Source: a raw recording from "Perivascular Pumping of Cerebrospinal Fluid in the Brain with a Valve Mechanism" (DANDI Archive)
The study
The authors image penetrating branches of the middle cerebral artery in living mice by two-photon microscopy, at two depths (0 and 100 µm), and puff air on the whiskers to study functional hyperemia, the blood-flow response to neural activity. They ask how arterial wall motion could move cerebrospinal fluid along the spaces around these vessels.

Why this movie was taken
It is one of many recordings from several mice, not chosen for what it shows, so it may be uneventful. A female C57BL/6JRj mouse, 87 days old, is imaged at depth 0 µm (upper plane). FITC dye in the blood (910 nm excitation) makes vessel lumens bright, so their width reports vessel diameter; walls and surrounding fluid are not labelled. In the single grayscale panel, the round profile near the centre is the penetrating artery in cross-section; other vessels lie around it. Protocol timing: baseline 0 to 30 s, air puffs 30 to 60 s, no stimulus 60 to 89 s. Each of the 178 frames averages 57 raw frames (about 0.5 s), so heartbeat pulsation is not resolved. Contrast is fixed, the image is enlarged 3x, and motion and bleaching are uncorrected. Comb-like edges are a scan artefact. Scale not recorded; the view may be rotated or mirrored.

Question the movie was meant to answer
Does the diameter of the artery's lumen change across the baseline, air-puff and post-stimulus periods, and if so, when and how?

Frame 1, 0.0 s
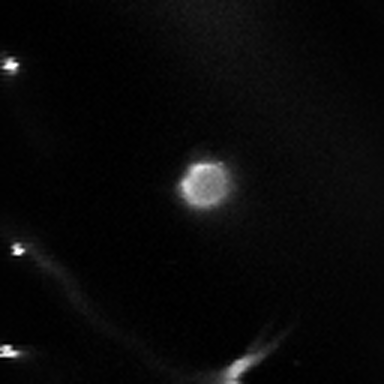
The penetrating artery is carrying blood from the pial branches of the middle cerebral artery down into the cortex, and its tone at rest sets how much flow reaches the tissue below. Its lumen, filled with FITC-labelled plasma, appears as a nearly round, open disc, as expected where the vessel is cut across its axis. Its rim is brighter than its core, most strongly on one side, probably because red cells, which exclude the dye, crowd the centre of the stream and leave a plasma-rich layer at the wall. Dye held at the endothelial surface could add to this.

Around the lumen lie endothelium, a ring of smooth muscle and a fluid-filled perivascular space, all unlabelled and so lost in the dark surround. In other work, whisker-evoked neural activity relaxes this smooth muscle through neuronal, astrocytic and endothelial signals, widening the artery within seconds. An outward-moving wall would squeeze the surrounding fluid space, which is why lumen width matters here.

The puffs start at 30 s, so this is the unstimulated artery, its smooth muscle presumably partly contracted. One frame gives a reference calibre but cannot show whether tone is steady or already drifting through spontaneous vasomotion. The smaller neighbouring vessels, including a branching one, are also perfused with dye, but their type is uncertain.

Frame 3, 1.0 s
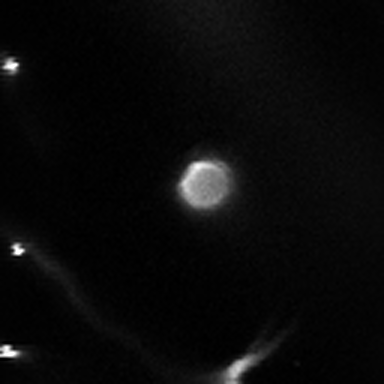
The artery widens before any whisker stimulation. Its lumen gains about 1% in the first half second and 3 to 4% by 1.0 s, more than the roughly 1% wobble between frames. The edge moves out mainly along the arc with the strong plasma rim and its neighbouring shoulder, and the notched, patchy rim fills into a smoother arc.

If this is a change in tone, the smooth muscle has relaxed a little, as in spontaneous vasomotion, after a brief arousal when scanning began, or because a rise in pressure stretched the wall. Vasomotion in other work usually cycles over about ten seconds, so one second would be only a fragment of such a cycle. A small axial settling of the brain or the focus could contribute, because during this first second the artery's edge is softer and the dye signal slightly weaker.

The neighbouring vessels stay perfused without obvious widening. The resting calibre is therefore not yet a fixed reference.

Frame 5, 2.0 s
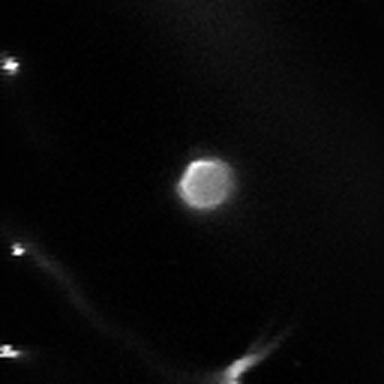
The artery goes on widening before any whisker stimulation, with its lumen gaining another 4 to 5% in this second and 7 to 8% since the start. The gain builds through the intermediate frame, so it is a continuous rise over about two seconds and not an abrupt step.

This pace suits smooth muscle relaxing in spontaneous vasomotion, or with arousal or a rise in pressure, none of which was measured. In two other recordings of this mouse, one at the deeper plane, the artery also starts narrow and widens by about 7% within the first five seconds. The rise therefore probably belongs to the start of scanning, as a response of the animal or a settling of the focus, more than to a chance vasomotion cycle.

The wall moves outward all round, including under the strong plasma rim, and least along the flank next to that rim, so a squeeze on the perivascular fluid would be only mildly lopsided. The bright neighbouring vessels hold their positions, which argues against a sideways brain shift, but a small axial movement remains possible.

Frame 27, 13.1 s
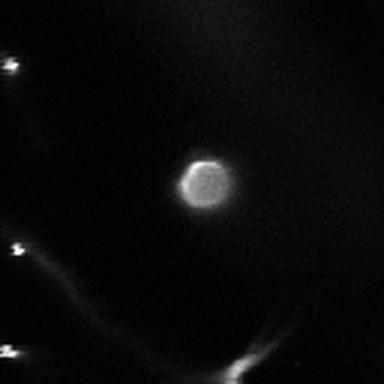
The artery holds its early widening for several seconds and then gives it back while still unstimulated. Its lumen stays near the calibre of 2 s until about 5.5 s, gains another 2% or so to its widest at about 7 s, then drifts about 5% narrower by 13 s, with small wobbles but no sharp step. The smooth muscle is probably regaining tone, so the early gain and later loss look like one slow swing, perhaps following a brief arousal. One swing cannot establish a rhythm, and a slow fall in pressure would also fit.

The wall withdraws on all sides after 7 s, most along the facet beside the strong plasma rim and its shoulder, and least at the flank next to the rim. Slow axial drift through a tilted artery could mimic this unevenness. The bright neighbouring vessels hold their place and width, so sideways brain motion is unlikely.

As the lumen shrinks, the fluid space around it would probably gain room on most sides. Any puff response must exceed this resting swing.

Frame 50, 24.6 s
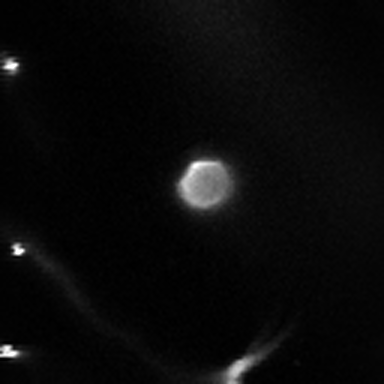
The artery goes on narrowing until about 18.5 s and then widens again, all before any puff. Its lumen loses another 3 to 4% after 13 s, reaching a calibre about 8% below its maximum at 7 s, then regains some 4 to 5% by 24.6 s. Most of this return comes between 19 and 21 s. The smooth muscle has probably tightened and then relaxed again.

The fall from 7 s alone takes about 12 s, so this is a slow, irregular fluctuation in tone, slower than a ten-second vasomotion rhythm. In anaesthetised mice, penetrating arterioles oscillate spontaneously by about 5% near 0.13 Hz [PMC10942987], so the size of this swing is in a plausible range although its pace is slower.

During the return the wall moves out most opposite the flank next to the strong plasma rim and at the shoulder, and least at that flank, while the facet beside the rim stays flat. Uneven tone around the muscle ring or outside tethering could do this, as could a slight axial shift. The neighbouring vessels keep their positions and widths, so a sideways brain shift does not explain it.

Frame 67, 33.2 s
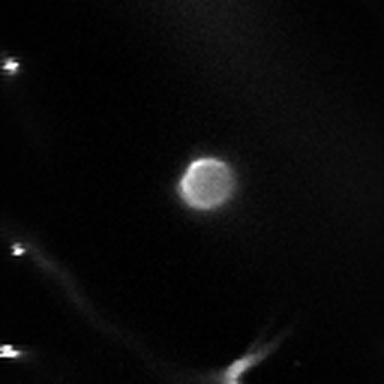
The artery begins to widen about three seconds after the whisker puffs are due to start, as an early hyperemic response would. Its lumen creeps up by about 1% to 26.7 s, slips back before 30 s, and is flat through 32.7 s. Then it gains about 4% in the half second to 33.2 s and becomes rounder. The earlier regain had ended by puff onset, so the artery did not enter stimulation already dilating.

Whisker-evoked signals usually start to dilate rodent arterioles within one to two seconds [PMC11369082], so this lag is somewhat long. The puff times are only nominal, and a slower arousal response to the puff could also give such a delay. The gain so far is no bigger than the unstimulated swing.

The flattened facet bows outward and the far wall also advances, while the flank beside the strong rim stays almost fixed. The facet is therefore not rigid, though restraint along that flank remains possible. The neighbouring vessels hold position and width, arguing against sideways motion but not a small axial shift.

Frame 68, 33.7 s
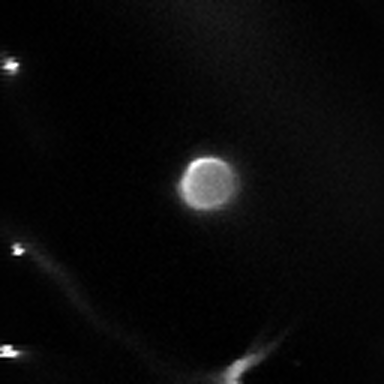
The artery keeps widening about 3.7 s into the puffs, so its smooth muscle is probably still relaxing. Its lumen gains another 4% or so in half a second, several times the frame-to-frame wobble, and is now about 9% wider than at puff onset. The rise is as fast as any seen at rest, which suits a building hyperemic response. A spontaneous swing or arousal caused by the puff could still give the same course.

The wall opposite the flank next to the strong plasma rim moves far, and the neighbouring shoulder and facet fill out so that the outline becomes rounder, while the rim-side flank moves least. The squeeze on the perivascular fluid would therefore again fall mostly on the mobile side, although that fluid is unlabelled.

The bright neighbouring vessels stay in place, so the artery is not simply sliding sideways. The faint arms of the branching vessel dim by roughly a tenth, however, so a slight axial shift may accompany the widening.

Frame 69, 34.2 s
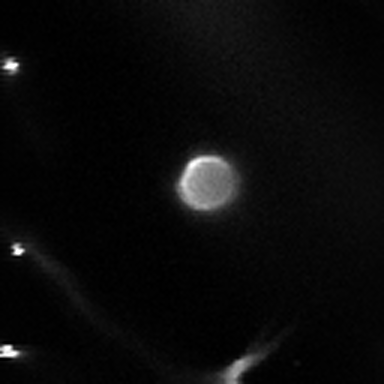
The artery is still dilating about 4 s into the puffs, so its smooth muscle is probably still relaxing. Its lumen gains roughly another 3% in half a second, the third consecutive rise. The gain since puff onset is now about 13%, beyond the resting swing of about 8%. That strengthens the case for functional hyperemia, although arousal by the puff could add to it.

The wall on the side with the strong plasma rim now moves outward, as does the adjoining arc, while the opposite side advances too. The rim-side flank is therefore not firmly tethered; it may simply yield less, or at wider calibre. Any squeeze on the unlabelled perivascular fluid would now reach that side too.

The bright neighbouring vessels hold position, so sideways motion cannot explain the growth. The branching vessel's arms are now about a fifth dimmer than just before the rise, so the tissue may also have shifted slightly in depth, or wider vessels overhead may absorb more light. The artery's own edge stays sharp and its core equally bright, so loss of focus is unlikely to be the main cause of the widening.

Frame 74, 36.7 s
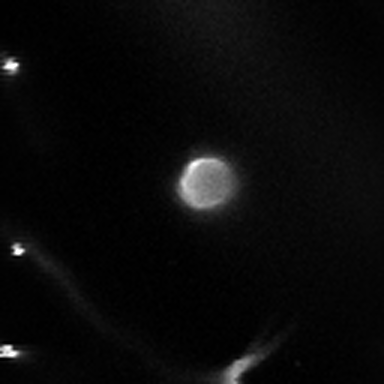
The artery stops dilating and begins to narrow although the puffs should still be running, so its smooth muscle is probably regaining some tone. Its lumen is widest at 34.2 to 35.2 s, about 13% above its calibre at puff onset, then shrinks progressively to 36.7 s, giving back roughly two fifths of the gain.

A peak four to five seconds into stimulation fits the early phase of functional hyperemia. In awake mice given 30 s of whisker puffs, arterioles peak within 5 s and then widen further while the stimulus lasts, even though neuronal calcium declines [PMC9780254]. A fall this early is therefore not the usual sustained course. Adaptation, vasoconstrictor signals, a passing startle or a spontaneous swing in tone could each cause it, and none was measured.

The facet beside the strong plasma rim and the wall opposite the rim-side flank both draw inward most, while that flank hardly moves. The mobile sides are thus the same as in the dilation, and the perivascular space probably regains room mainly there. The bright neighbours stay put, though a small axial shift remains possible.

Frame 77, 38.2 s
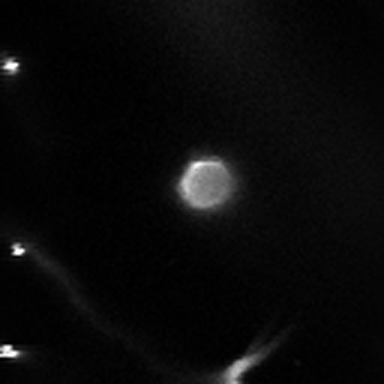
The artery keeps constricting although the puffs should still be running, so its smooth muscle is probably still regaining tone. Its lumen narrows progressively by another 4% or so over 1.5 s, leaving it about 3% wider than at puff onset, eight seconds in. The dilation so far is therefore a brief transient, not a plateau sustained by the stimulus. That fits an early hyperemic peak followed by adaptation or active constriction, but also a startle or arousal response to the first puffs. A later rise could still follow.

The wall opposite the rim-side flank, the shoulder and the facet draw inward most, while that flank moves least. The outline becomes more angular as the facet flattens, perhaps because tone returns unevenly around the muscle ring. Dye glow persists just outside the facet, so blur from a wider level or an axial shift may contribute. The bright neighbours stay put, so sideways motion does not explain the narrowing, which would probably return room to the perivascular space mainly on the moving sides.

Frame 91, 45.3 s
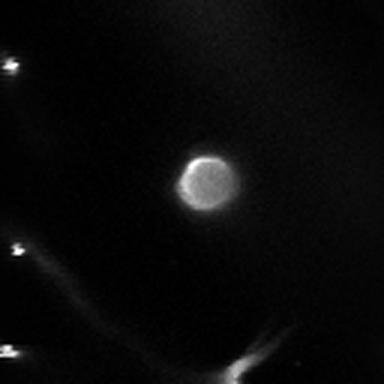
The artery finishes its first constriction, then dilates a second time while the puffs should still be running. Its lumen reaches its calibre at puff onset by about 40 s and holds there to 43.8 s. It starts up at about 44.3 s and by 45.3 s is about 10% wider than in the trough and 7% wider than at 38.2 s, so most of the rise takes only a second.

The smooth muscle has probably relaxed again. The late rise that remained possible has now begun, although it could be a sustained second phase of hyperemia, renewed arousal or movement, or vasomotion. The two rises start about 12 s apart, which suits a roughly ten-second vasomotion rhythm, perhaps evoked or amplified by the stimulus, but two rises cannot establish one.

The facet bows outward again and the wall opposite the strong rim's flank advances, while that flank moves least, so any perivascular squeeze would be lopsided. The bright neighbours stay put, but a small axial shift remains possible.

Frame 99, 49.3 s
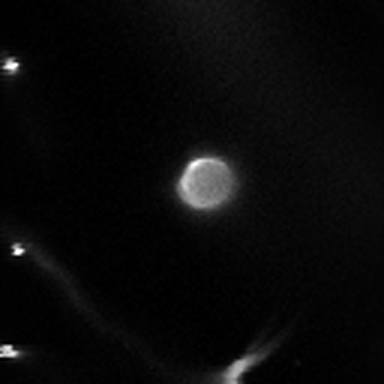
The artery's second dilation peaks and starts to reverse while the puffs should still be running, so its smooth muscle is probably regaining tone again. Its lumen widens by another 3% to a peak at about 46 s, some 14% above its calibre at puff onset, then narrows steadily from about 47 s. By 49.3 s it has lost about 5%, a little below its width at 45.3 s but still about 8% above the trough between the two peaks.

The late rise therefore does not settle at its maximum, which weakens a sustained second phase of hyperemia. The two peaks lie about 12 s apart, which better suits slow vasomotion, perhaps amplified by stimulation, though repeated arousal could do the same.

The wall draws inward mainly along the facet beside the strong rim and on the side opposite the rim-side flank, while that flank moves least. The bright neighbours stay put, but the branching vessel's arms dim by about 15% at this peak as they did at the first, so each dilation may come with a slight axial shift or with more light absorbed by the blood above.

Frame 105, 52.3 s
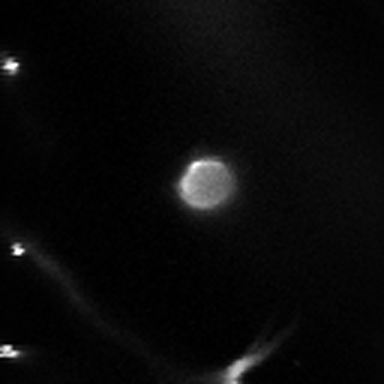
The artery goes on giving back its second dilation while the puffs should still be running, so its smooth muscle is probably still regaining tone. Its lumen narrows by about 4% over three seconds, pausing until about 50.8 s and then slipping faster to 51.8 s, and it remains some 4% wider than at puff onset. From about 50.8 s the facet beside the strong plasma rim flattens again. That arc and the wall opposite the rim-side flank draw in most, while the flank itself barely moves.

The same angular shape came with the first constriction, so it probably marks higher tone acting unevenly around the muscle ring, or uneven outside support. A slight axial shift could still contribute.

This decline is slower than the fall after the first peak, which was complete in about five seconds. The artery may thus be slower to regain tone as stimulation goes on, or some relaxing drive persists. The two cycles are not identical, which weakens a strictly regular vasomotion rhythm, although their spacing says little yet. The bright neighbours stay put, arguing against sideways motion.

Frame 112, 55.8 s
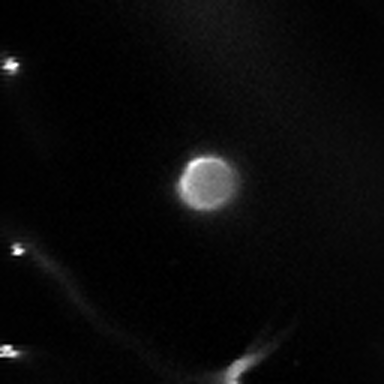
The artery begins a third dilation while the puffs should still be running, so its smooth muscle is probably relaxing again. Its lumen stays narrow and angular through about 54.3 s, though about 3% wider than at puff onset. It then begins to round out at 54.8 to 55.3 s and is about 8% wider by 55.8 s.

This rise starts about 10 s after the second, which itself began about 12 s after the first. The near-regular spacing restores support for slow vasomotion, which the 52.3 s note had weakened. Stimulation may have evoked or strengthened it, but repeated arousal, or bursts within the puff train, could pace the artery similarly.

The flattened facet and its shoulder bow outward most and the wall opposite the rim-side flank advances, while that flank moves least, so any perivascular squeeze would again be lopsided. The bright neighbours stay put, but the branching vessel's arms dim by nearly a fifth, as in the first two dilations, so a small axial shift may contribute.

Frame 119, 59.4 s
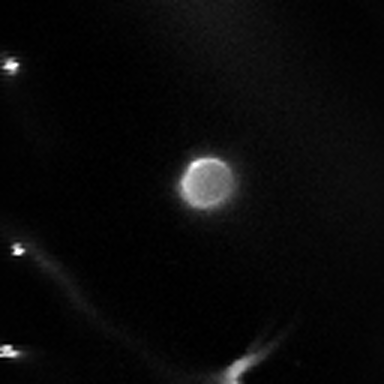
The artery's third dilation ends and partly reverses before the puffs are due to stop, so its smooth muscle is probably regaining tone without waiting for the stimulus to end. Its lumen reaches a peak at about 56.3 s, some 12% above its calibre at puff onset, then narrows gradually, losing about 5% by 59.4 s. That is little more than half of the latest rise, so the artery is still 6 to 7% wider than at puff onset.

Three dilations now peak 10 to 12 s apart, and each falls back during stimulation. This strengthens the case for slow vasomotion, perhaps evoked or amplified by the puffs, over one sustained hyperemic plateau. The troughs have nevertheless risen, from about the pre-puff calibre to about 3% above it, so a modest sustained relaxation may lie beneath the peaks. Repeated arousal or a patterned puff train could set the same pace.

The wall withdraws on every side, and the outline stays fairly round. The perivascular space therefore probably regains room more evenly than before. The bright neighbours stay put, though a small axial shift remains possible. Because the narrowing began before 60 s, its continuation afterwards could not simply be credited to puff offset.

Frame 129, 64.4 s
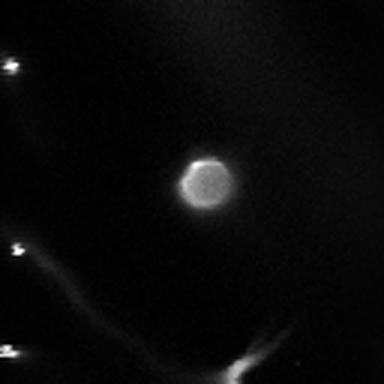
The artery shows no distinct response to the end of the puffs at 60 s; its smooth muscle simply goes on regaining tone as before. Its lumen narrows by about 3% over five seconds, smoothly and with no step at puff offset. From about 61.9 s the facet beside the strong plasma rim flattens, and by 64.4 s the outline is distinctly angular, as in the earlier narrow phases.

The artery was still 6 to 7% wider than before stimulation when the puffs stopped, and 3 to 4% of that remains at 64.4 s. Fading hyperemia and the falling phase of a slow vasomotion cycle would look alike here. The earlier spacing predicts another rise at about 65 to 67 s. If it comes without puffs, it would favour vasomotion, or arousal, over a patterned stimulus.

The facet, its shoulder and the wall opposite the rim-side flank withdraw, while that flank stays still, so the perivascular space probably regains some room on those sides. The bright neighbours stay put, though a slight axial shift could also sharpen the facet.

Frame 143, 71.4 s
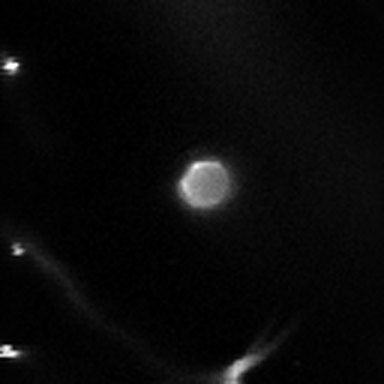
The artery completes its return to the pre-puff calibre and does not make the rise that the earlier spacing predicted for about 65 to 67 s. Its lumen loses the remaining 3 to 4% by about 69 s, roughly nine seconds after the puffs were due to stop, and then holds. The smooth muscle has probably finished regaining its resting tone. The lumen is angular throughout, as the facet and the wall opposite the rim-side flank edge inward, with no rounding like that of the earlier dilations.

The missing rise weakens a self-sustaining ten-second vasomotion rhythm. It fits better with dilations that needed the puffs, either driven or amplified by whisker input or by the arousal it caused. One missed cycle is not decisive, since the unstimulated rhythm was also irregular.

A small bright neighbouring vessel dims at 71.4 s without moving. Its brightness also flickers at other times while the artery is steady, so passing red cells are the likelier cause.

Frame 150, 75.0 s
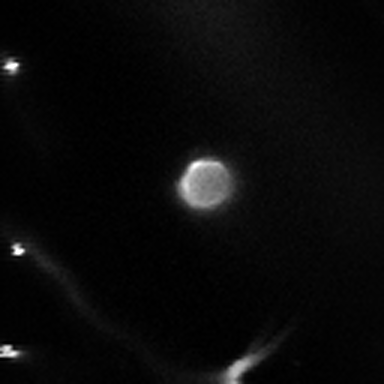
The artery makes a small spontaneous dilation about 14 s after the puffs were due to stop. Its lumen stays at the pre-puff calibre until 73.9 s, then widens by 2 to 3% over about a second and is still wider at 75.0 s. The smooth muscle has probably relaxed slightly. The gain is small but lasts over successive frames, so it is more than wobble.

The wall moves out by the same pattern as in the larger dilations: the facet, the shoulder and the wall opposite the rim-side flank shift, and that flank shifts least. The outline stays fairly angular, with none of the full rounding seen during the puffs.

Tone therefore still varies without stimulation, but this rise is only about a fifth as large as the three during the puffs. That supports the view that those depended on stimulation or the arousal it caused, or that stimulation amplified a weak resting fluctuation. The bright neighbours stay put, though a slight axial shift could contribute to so small a change.

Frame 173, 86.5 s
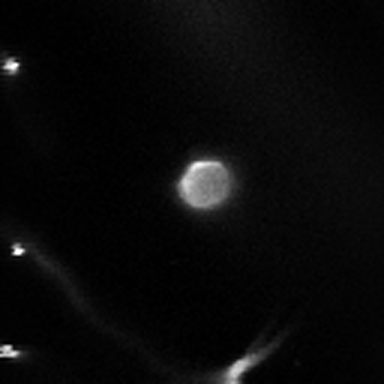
The artery holds its small spontaneous dilation for about five seconds, then gives it back. Its lumen stays 2 to 3% above the resting calibre until about 79 s, narrows to that calibre by 81 s, and afterwards wavers within about 1 to 2% of it. The smooth muscle probably relaxed briefly and then regained its tone.

This shows that tone still fluctuates at rest, but about 26 s have now passed since the puffs were due to stop without a large, rounded dilation, compared with three in the 30 s of stimulation. That strengthens the link to whisker input or the arousal it caused, and weakens a self-sustaining ten-second rhythm of the same size. One trial cannot separate these causes.

With so little wall motion, the artery probably displaces little perivascular fluid on this slow timescale. The bright neighbours stay put and the lumen remains angular, so nothing suggests a larger response hidden by sideways motion.

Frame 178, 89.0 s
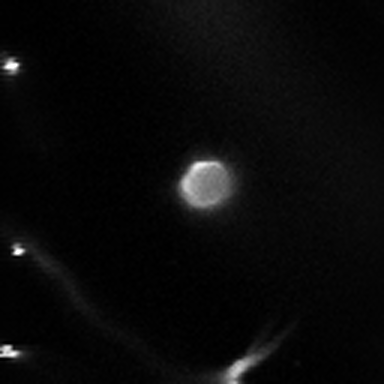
The artery stays near its resting calibre to the end, narrowing by at most 1 to 2% over the last 2.5 s, so its smooth muscle is probably holding nearly steady tone. Its lumen stays angular, with the facet beside the strong plasma rim intact. So small a loss is no more than the slow drift seen at rest.

Across the recording, the lumen widens by 7 to 8% in the first two seconds, and then swings by about 8% at rest, from a maximum near 7 s to a minimum near 18.5 s. During the puffs it dilates three times by 12 to 14%, peaking at about 35, 46 and 56 s. It returns to its pre-puff calibre some nine seconds after the puffs should stop, and makes only one small rise of 2 to 3% near 75 s. Each large dilation reverses while the puffs should still be running, so the response looks phasic rather than sustained. Whisker-driven hyperemia, vasomotion amplified by the stimulus, and repeated arousal all remain possible. Repeated trials, with behaviour and focus tracked, would be needed to separate them and to exclude a contribution from axial motion.

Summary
Smooth muscle around a penetrating artery sets its calibre, and so how much blood reaches the cortex below. Whisker-evoked signals are known to relax this muscle, and the outward-moving wall could displace perivascular fluid. Here the artery's FITC-filled lumen starts narrow, widens by 7 to 8% in two seconds, peaks near 7 s, narrows by about 8% to 18.5 s, then recovers before the puffs start at 30 s. It dilates from about 33 s and peaks three times, near 35, 46 and 56 s, at 12 to 14% above its calibre just before the puffs. It returns fully after the first peak but only to about 3% above that calibre after the second, and is still 6 to 7% wider at 59.4 s. It then narrows smoothly, with no step at puff offset, back to its pre-puff calibre by about 69 s. One small rise of 2 to 3% follows at 74 to 79 s. Smooth muscle probably relaxed in repeated bouts, perhaps on a modest sustained dilation, but neither muscle activity nor fluid was imaged.

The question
Yes for when and how much; only partly for why. The lumen changes in all three periods: a slow unstimulated swing of about 8%, three larger and faster dilations during the puffs, and a gradual return afterwards. At 45.3 s it is about 16% wider than at 0.0 s and 11% wider than at 89.0 s. The rise about three seconds after puff onset supports functional hyperemia. In four of five other recordings checked, from this and another mouse, the artery also dilates to a peak near 35 s. The later peaks are less reproducible: a second recording of this mouse at this depth peaks near 35, 55 and 62 s, the last after the puffs should have ended, and one of another mouse peaks only once. The first dilation is thus the best candidate for a puff response. The cause of the later ones is open, since arousal or vasomotion could contribute. Steady neighbours argue against sideways motion. The arms of the branching vessel dim by 15 to 20% at every peak, so a slight axial shift may accompany each dilation. The artery's edge stays sharp, however, and dilations of similar size appear at 100 µm in the same mouse, so axial shift is unlikely to be the whole explanation.

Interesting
1. The wall moves unevenly. The flank next to the strong plasma rim shifts least in each large dilation, while the facet beside the rim and the wall opposite the flank move several times farther. Local tethering or uneven muscle could direct fluid displacement to one side. Perivascular spaces around penetrating arteries are often off-centre in other work [PMC6585017], so the side with more fluid might also yield more. I am fairly confident in the pattern but not its cause; image stacks with labelled wall and perivascular space would test it.

2. The artery does not hold one plateau through 30 s of puffs. In awake mice, arterioles given 30 s of whisker puffs peak within 5 s and then widen further while stimulation lasts [PMC9780254]. Here dilations recur every 10 to 12 s and fall back between. Stimulation may amplify vasomotion, or arousal may recur. I am confident of three peaks, but not of a rhythm, because their timing differs between recordings. Repeated trials with different puff patterns, pupil and locomotion tracking, and smooth muscle calcium imaging would separate these.

3. The narrow lumen is angular at 89.0 s but rounder at 45.3 s, and the facet returns in each narrow phase. Facets could mark uneven muscle tone or folding of the inner wall. I have moderate confidence in the pattern and low confidence in the cause, because an axial shift could look similar. Labelled endothelium and smooth muscle, imaged in fast stacks during a vasoconstrictor and a vasodilator, would tell.

